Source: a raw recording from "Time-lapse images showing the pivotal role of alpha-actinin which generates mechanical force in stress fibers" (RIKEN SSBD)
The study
The authors express in C2C12 myoblasts either an shRNA against all four isoforms of the actin crosslinker alpha-actinin (a knockdown, not a knockout) or a non-targeting shRNA. The dataset holds two-colour confocal time-lapses of stress fibers, FRAP of GFP-actin, and phase-contrast migration movies.

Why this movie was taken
It is one of several two-colour recordings of control cells, made for comparison with knockdown cells; it was not selected for any particular event. It shows a live cell with the non-targeting shRNA on a fibronectin-coated dish, 3-8 h after seeding, at 37 C and 5% CO2. Green is myosin IIA-GFP; magenta is LifeAct-mCherry (filamentous actin, including stress fibers); overlap looks white. Single panel, one confocal plane, so anything outside that plane is not seen. 61 frames, 60 s apart, 0 to 60 min; field 176 µm wide, 0.229 µm per pixel. No stimulus or drug is recorded. Each channel has its own fixed contrast, so colour balance does not give relative protein amounts. There is no drift or bleaching correction; gradual dimming or a colour shift is probably photobleaching (inferred).

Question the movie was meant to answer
How do myosin IIA, actin filaments and cell shape behave over an hour in a control cell, if they change at all?

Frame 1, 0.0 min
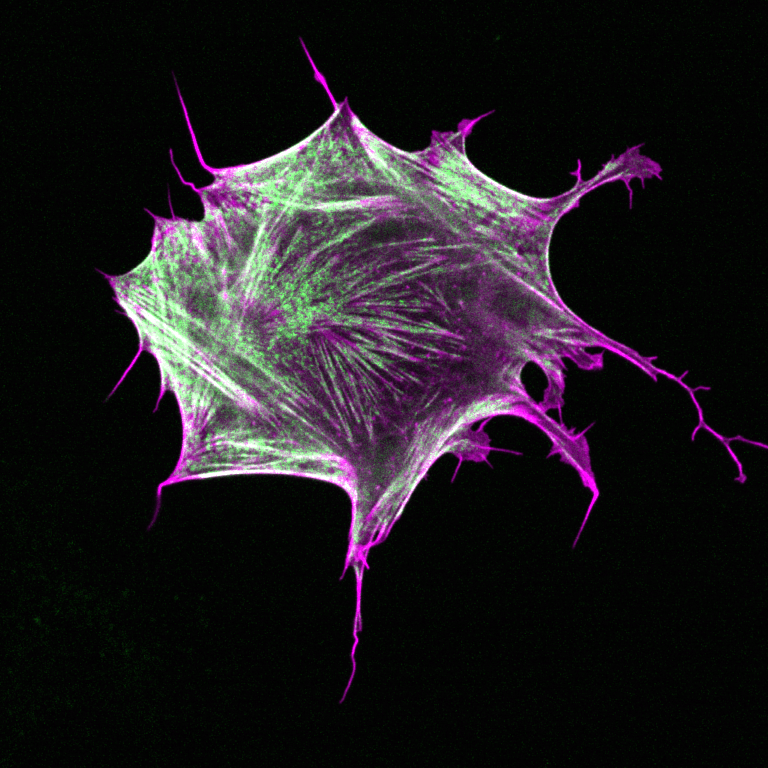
This myoblast is probably pulling against its own adhesions, although neither force nor adhesions are labelled. Actin filaments, reported by LifeAct, form bundles, and bipolar myosin IIA filaments slide them against one another. Alpha-actinin crosslinks the bundles, and focal adhesions anchor their ends to fibronectin, so sliding becomes tension rather than collapse. In C2C12 and other cells, removing alpha-actinin lets myosin and actin flow faster along stress fibers [PMC11347286]. Alpha-actinin should be present in this control, so the movie asks how stable or mobile such a network is over an hour before knockdown cells are compared with it.

The cell is well spread and its contractile system is already assembled. Its edge curves inward between pointed corners, and both myosin and actin line these arcs, as expected where line tension pulls the margin between anchored points. Inside, thick stress fibers run along the flanks, while thinner ones fan out from a central, myosin-rich meshwork. Myosin sits along many of them in short segments, as filament stacks would, but no regular repeat is resolved at this scale. Beyond the corners, actin continues into thin, sometimes branched processes with little detectable myosin. These are probably retraction fibers or filopodia, which one frame cannot separate. Small actin-rich, spiky fringes at several tips suggest local protrusion. The cell has no single obvious front, so any direction of travel remains open.

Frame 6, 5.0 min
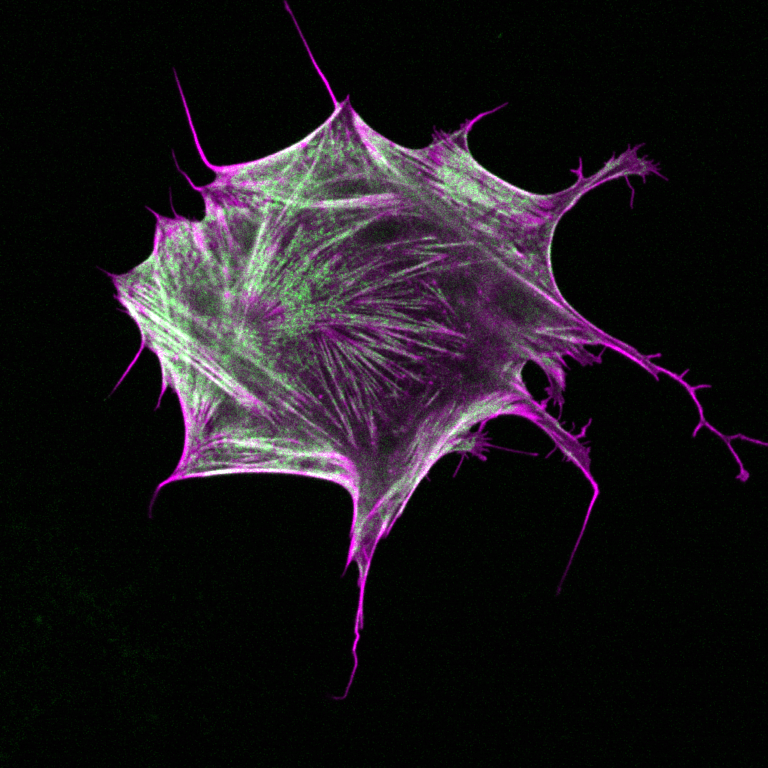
The cell is extending actin protrusions while its contractile core stays in place. Two thin processes, one above the upper apex and one from the bent lower-right corner, advance steadily by roughly 10 µm each, about 2 µm/min, while their bases barely move. Retraction fibers are left behind when a margin withdraws, so outward tip movement instead identifies these two as growing, filopodium-like processes. Actin polymerization at their tips probably drives them; little myosin IIA is detectable along them. The long branched process hardly changes and remains unclassified.

Several broad actin fringes at the corners shrink over the same minutes, exposing spikes. The cell is probably losing branched-actin sheets locally while bundled filaments persist or grow.

The curved margins, flank stress fibers and central fan keep nearly the same layout, suggesting that tension and anchorage stay balanced even as actin turns over at the periphery. Myosin's general dimming is probably bleaching, not disassembly.

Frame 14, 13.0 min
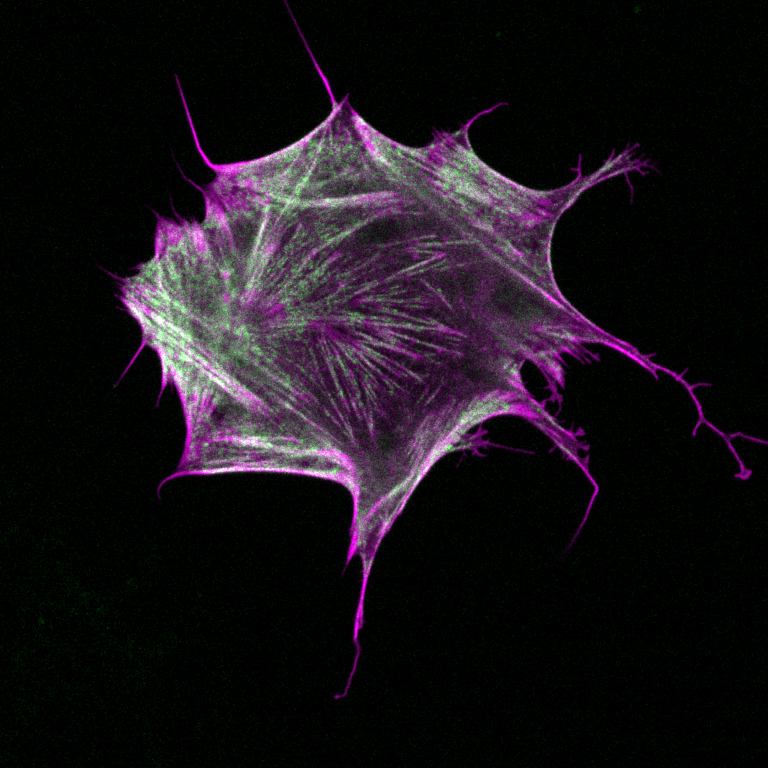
The cell keeps extending one thin process, begins to withdraw its left side and rearranges the myosin at its centre, while its large stress fibers hold. The process from the bent lower-right corner grows from about 27 µm at 5 min to about 32 µm by 9-10 min. It fades to 24 µm at 8 min and is back a minute later, then from 11 min its outer part swings sideways and fades again, leaving about 19 µm visible at 13 min. A free shaft moving out of the focal plane explains this better than disassembly. The lower-left processes do shorten, and the upper-right fringe loses more of its web, leaving spikes.

Centrally, the dense granular myosin thins most clearly between 8 and 10 min, more than along the left flank, so uniform bleaching does not fully explain it. Myosin filaments may be dispersing or joining the fibers now clearer there; equally, a cortical mesh may have left the confocal plane.

Near the upper-left margin, short actin bundles stand out because the myosin-bearing cytoplasm draws back about 2 µm from around them; LifeAct there does not rise. They may be anchored bundles being uncovered, or dorsal stress fibers. The larger arcs barely move, so anchorage still balances tension there.

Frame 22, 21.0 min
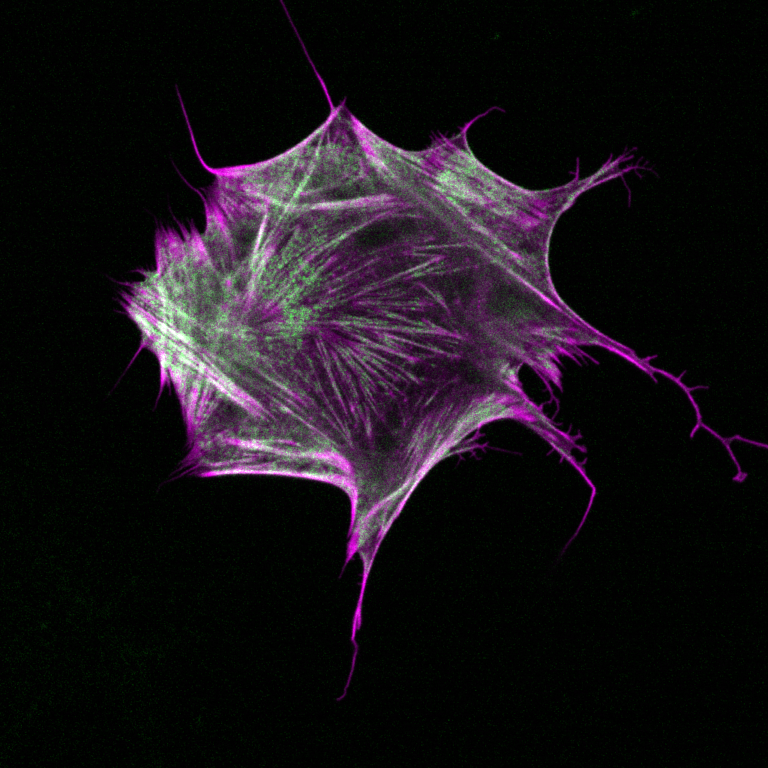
The cell is concentrating myosin IIA at its centre while its left margin slowly withdraws. Beside the actin-rich hub where many fibers converge, myosin filaments gather into a granular patch roughly 15-20 µm long. Short punctate rows gain contrast first, then the patch extends around the hub's inner side by 20-21 min, about a third brighter than at 18 min, with no matching LifeAct rise. Local brightening runs against bleaching, so the earlier central thinning was not a lasting loss. Myosin filaments may be assembling there or being drawn together by contraction, as in other cells where they align into stacks. Alternatively, a cortical mesh has settled into the confocal plane; the neighbouring fibers stay sharp, which argues against a whole-cell focus shift but not this.

At the lower-left corner, the curled process straightens and shortens, and a fan of actin spikes appears inside the cell's former outline. The myosin-bearing margin recedes about 4 µm there, so the spikes are probably retraction fibers rather than new protrusions. The upper-left margin draws back about 3 µm in the same way. The bent lower-right process keeps swinging, its faint end seen as far out as 32 µm at 17 min. The other arcs and the flank fibers barely move, so the loss is still local.

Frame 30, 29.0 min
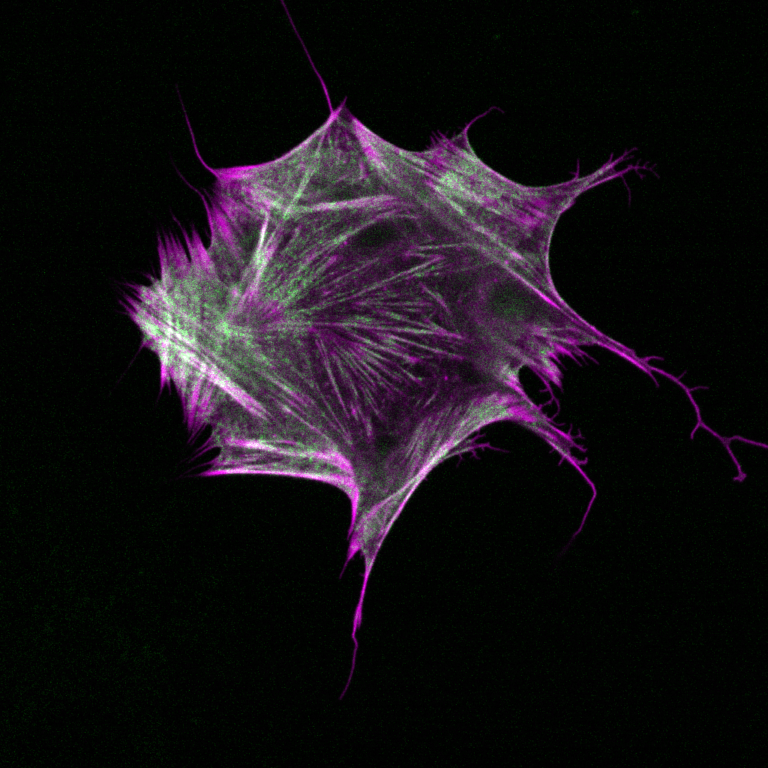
The cell is dispersing the myosin IIA patch it had just gathered at its centre. The part facing the fan of fibers thins first, mostly between 22 and 25 min, while the upper part lasts longer and resolves into punctate rows running along actin fibers. Bleaching would not clear one side of the hub in about three minutes. Either myosin filaments are disassembling or moving onto those fibers, or the mesh has left the confocal plane. After the thinning at 8-10 min, this second loss suggests intermittent, pulse-like myosin assembly, like the Rho-controlled contraction pulses of other adherent cells [PMC7710677], though two episodes cannot establish a rhythm. The LifeAct-rich hub persists, so the actin convergence does not depend on a dense local patch.

At the lower-left corner, the margin keeps withdrawing between the actin spikes and clear gaps open from about 23-24 min, reaching some 4 µm deeper by 29 min. The cell has probably lost local adhesion or membrane support there while the bundles stay anchored. The upper-left margin recedes by a similar amount, so its fringe separates into clearer spikes. The outer end of the left flank bundle is drawn in 1-2 µm while its inner end stays put. The opposite flank and large arcs hold, so these changes remain local.

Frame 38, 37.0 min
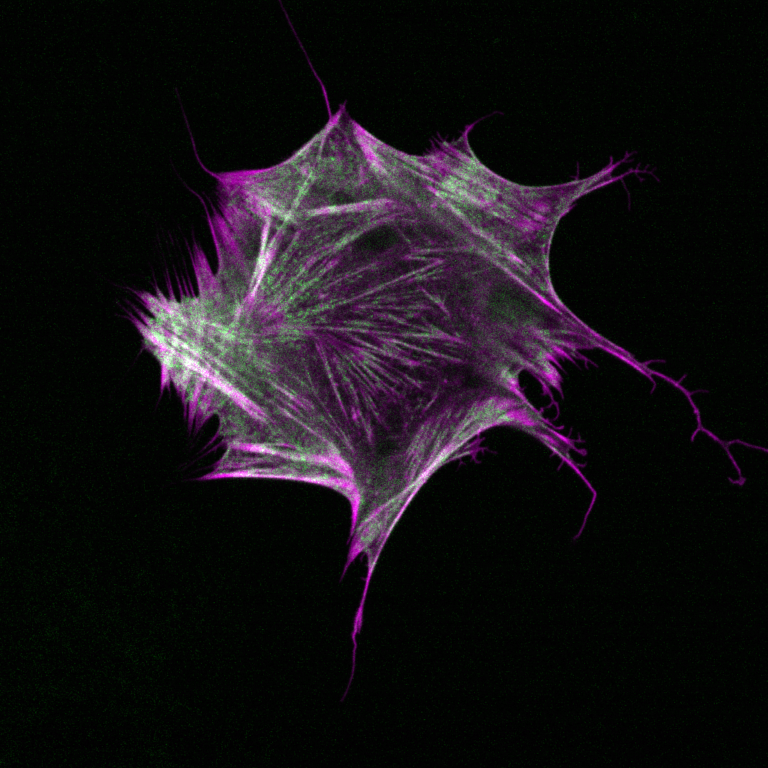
The cell is pulling back its left side faster, without losing its main anchors. Between the left tip and the upper-left corner, the web between actin spikes thins from about 33 min, and by 37 min the margin lies 6-10 µm further in than at 29 min. Area is lost here at about 17 µm²/min, roughly twice the earlier rate. Fine LifeAct-positive spikes remain outside it, reaching nearly as far as before. Here the base retreats while the tips stay, so many are probably retraction fibers rather than new filopodia. The notch at the lower-left corner deepens in the same way.

Myosin-rich cytoplasm lies just behind this edge, and the left flank bundle is shortening: myosin and actin marks in its outer part slide about 2 µm inward together, while its inner end is fixed. Contraction may therefore be pulling the edge in where adhesion or branched-actin support has weakened, but neither force nor adhesion is visible.

Centrally, no dense myosin patch re-forms. Myosin IIA stays in punctate rows along the fibers around the persistent actin hub, which fits filaments held on bundles. The bent lower-right process still shows its faint outer part at 31-32 min, then keeps only about 14 µm, probably real shortening. The large arcs and opposite flank hold. The retraction is thus local, not whole-cell migration.

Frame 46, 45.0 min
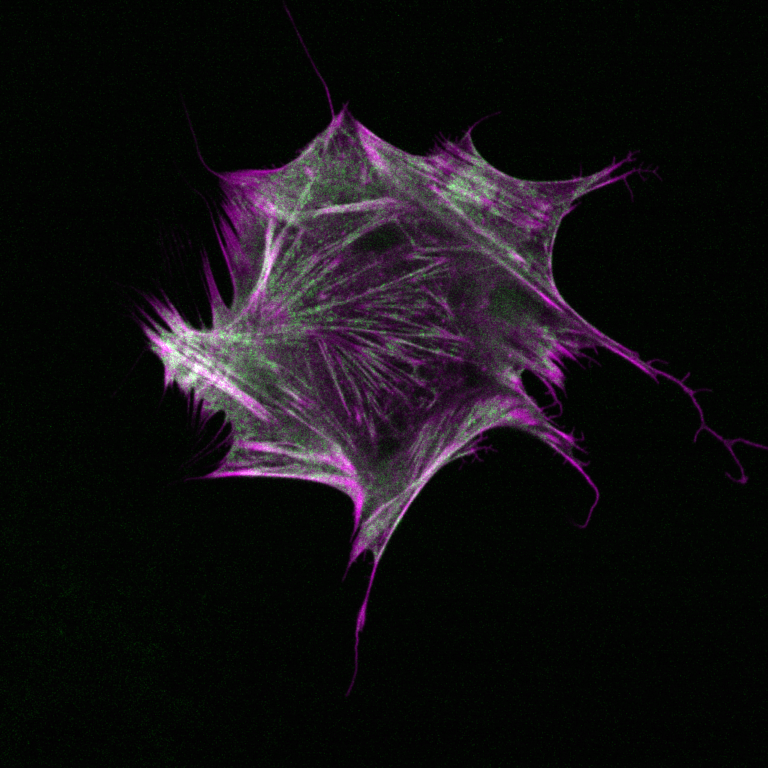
The cell's left side keeps retracting, and stress fibers there are being remodelled: one is shortening and another is turning into what looks like a new edge arc. Between the left tip and the upper-left corner, the margin withdraws a further 6-8 µm, narrowing the left lobe, while LifeAct-positive spikes stay behind, the thickest still rooted in the cell. This supports reading many of them as retraction fibers.

As the notch approaches, the previously straight, myosin-bearing bundle just inside it bows, clearly by 44-45 min, and its lower end comes to sweep toward the left tip. Its new curve resembles the concave arcs seen elsewhere. The bundle has probably taken up edge tension, either by sliding and joining marginal actin or by having its lower anchorage shift; adhesions are unlabelled, so these cannot be separated.

Along the left flank bundle, marks in both myosin and actin slide another 3 µm or so inward at the outer end and progressively less toward the fixed inner end. This gradient is what contraction of serial units would give. Myosin IIA stays dense in the narrowed lobe, but LifeAct rises there at least as much relative to the fan, so compaction probably concentrates both. The actin hub, central fan and opposite flank hold, so the cell absorbs the retraction locally.

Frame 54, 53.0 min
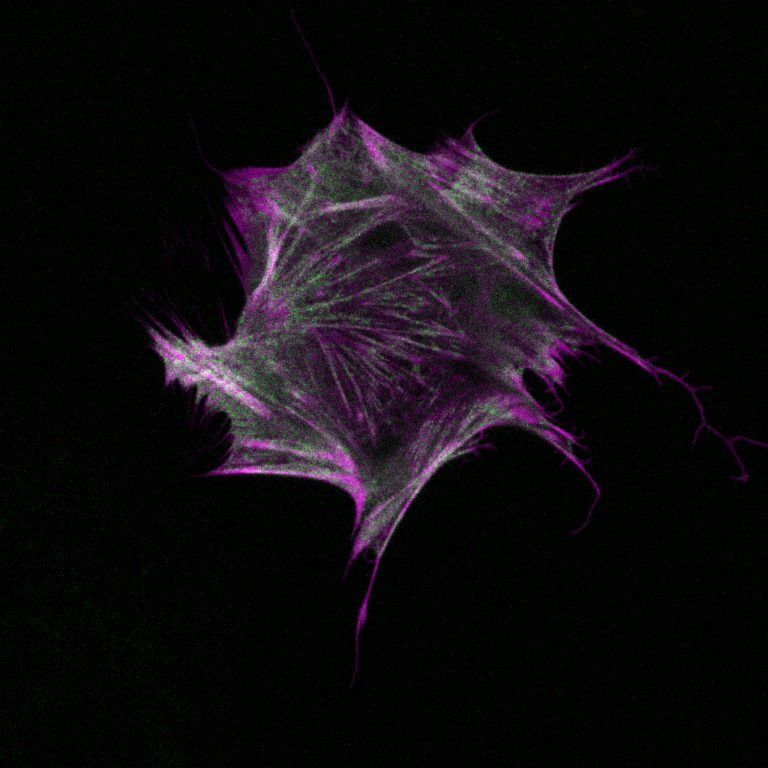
The cell has drawn its left margin in until the curved, myosin-bearing bundle lies at the edge. This strengthens the earlier reading that the bundle was becoming an edge arc. The notch floor deepens by only about 3-5 µm, but the notch widens as the spike's base is absorbed, so the area cleared, about 200 µm² at 24 µm²/min, matches the previous eight minutes. The retraction has not yet slowed. The thick actin spike still rooted there narrows from about 48 min and is barely visible by 52-53 min, leaving a smoother concave edge between the left tip and the upper-left corner. The spike's bundle has probably disassembled or been drawn in once it lost its support, though a thin remnant could lie below detection. With myosin and actin along the new margin, the arc probably carries line tension between the two corners.

The left flank bundle goes on shortening, its outer marks sliding inward at roughly 0.4 µm/min, so contraction along it probably still helps to pull the lobe in. Myosin IIA stays in rows along the central fan, and no dense patch returns. The actin hub, opposite flank and right-hand arcs hold, so the cell has reshaped one side without losing its anchored framework.

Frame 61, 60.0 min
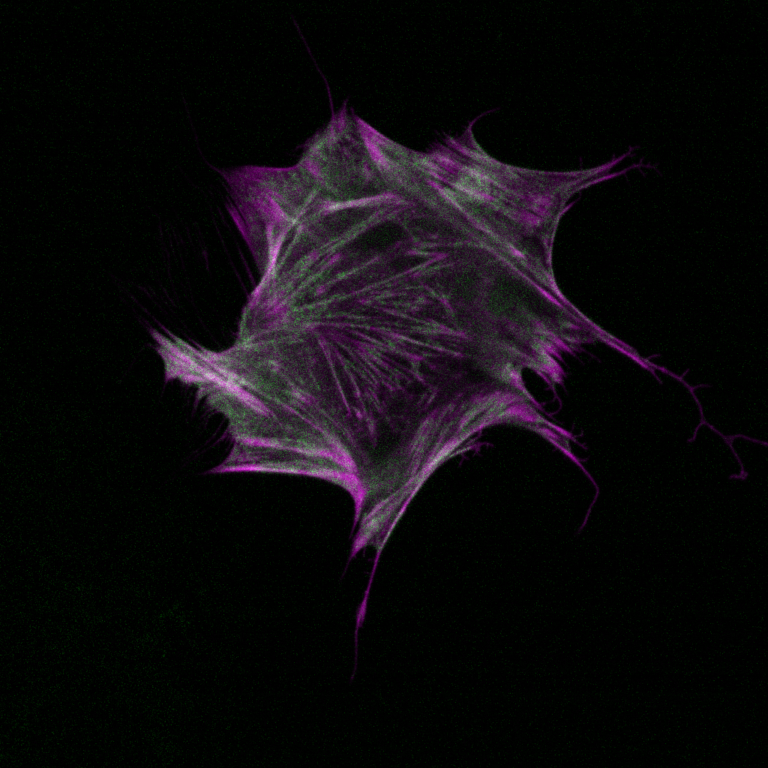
The cell's left margin is nearing rest, now that an actin- and myosin-bearing arc forms much of its edge. The notch moves inward only about 2-3 µm, area loss falls to less than half its earlier rate, and the margin comes to lie beside the actin hub. The last thin spike within it fades, while faint LifeAct-positive fibers persist outside. The arc and the mesh behind it may now resist further withdrawal. Waning contraction would look similar, but the left flank bundle still slides inward at about 0.3-0.4 µm/min, which argues against a general loss of contraction.

A thin actin bundle running from the notch toward the fan, faint at 53 min, is clear by 55-56 min. The cell may be aligning cortical actin along a new line of tension; a mesh settling into focus is also possible. Beside the upper apex, the neighbouring arc dents inward by 2-3 µm, exposing short spikes, so withdrawal now touches a second margin.

Myosin IIA stays in rows along the fan, and its general dimming fits bleaching. Over the hour, this control cell has lost about 15% of its spread area, remodelled its left side and thin processes and redistributed central myosin, while its fan, opposite flank and most corners held. It shows local contraction and turnover within a stable framework, without clear net migration.

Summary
This myoblast probably holds its shape by balancing myosin IIA contraction of actin bundles against anchorage to fibronectin; neither force nor adhesions are labelled. At 0 min, tense-looking concave arcs joined its corners, with flank stress fibers and a fan of fibers inside. Two thin processes grew about 10 µm by 5 min. One reached about 32 µm by 9-10 min, swung in and out of focus until about 32 min, and only then stayed short. Central myosin IIA thinned at 8-10 min, gathered into a patch by 20-21 min and dispersed at 22-27 min, while the neighbouring actin hub persisted. The left side began to withdraw within the first 15 min, leaving actin spikes inside its former outline. Its retraction sped up from about 3 µm²/min to 24 µm²/min at 37-53 min, then slowed after about 54 min. A straight bundle there bowed by 44-45 min and lay along the edge by 53 min.

Compared end to end, the left tip retreated about 15 µm and its flank bundle shortened, with myosin and actin marks sliding together toward its fixed inner end. The upper-left arc, smooth at first, is kinked by 60 min. The fan, the hub and most corners changed far less. Spread area fell by about 15%.

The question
The movie answers this partly. Cell shape is clear: the left side retracts substantially (13 to 60 min) without clear whole-cell migration. Actin behaviour is also fairly clear: the fan shows no net sliding, peripheral fringes shrink to spikes, one bundle becomes an edge arc and the left flank bundle shortens (29-60 min). Myosin IIA stays in punctate rows along fibers and moves with actin in the flank bundle. It also forms a transient central patch (18-27 min), but one confocal plane cannot separate assembly from movement into focus. Bleaching prevents conclusions about total myosin or actin. Tension, adhesion loss and molecular turnover are not measured. Two other control cells, each seen for 10 min, kept their outlines nearly unchanged, so this retraction may not be typical. Nothing here shows what alpha-actinin contributes; in other work its depletion speeds myosin and actin flow along stress fibers [PMC11347286].

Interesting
1. The left flank bundle shortens from roughly 40 to 30 µm as its outer end retreats. Marks along it converge by roughly a third to a half, fastest at the outer end and late in the hour. This favours shortening along the bundle over disassembly at its tip alone. I am fairly sure of the sliding, not of what releases the outer end. Tracking myosin spacing with labelled alpha-actinin, plus a paxillin marker, would test it; knockdown cells should slide faster.

2. Central myosin IIA gathers and disperses without a matching LifeAct change. This could be a pulse of RhoA-driven filament assembly, as in other adherent cells [PMC7710677]. Confidence is low to moderate, because a mesh crossing the focal plane would look similar. Faster z-stacks with a RhoA sensor, with and without ROCK inhibition, would test it.

3. While the left side retracts, the margin beside the upper-right process shifts outward by 4-5 µm. The cell may be starting to polarise; alternatively, an arc may simply be relaxing, and phototoxicity could have triggered the retraction. Confidence in polarisation is low. Longer, lower-dose imaging with adhesion markers and traction-force microscopy would help.

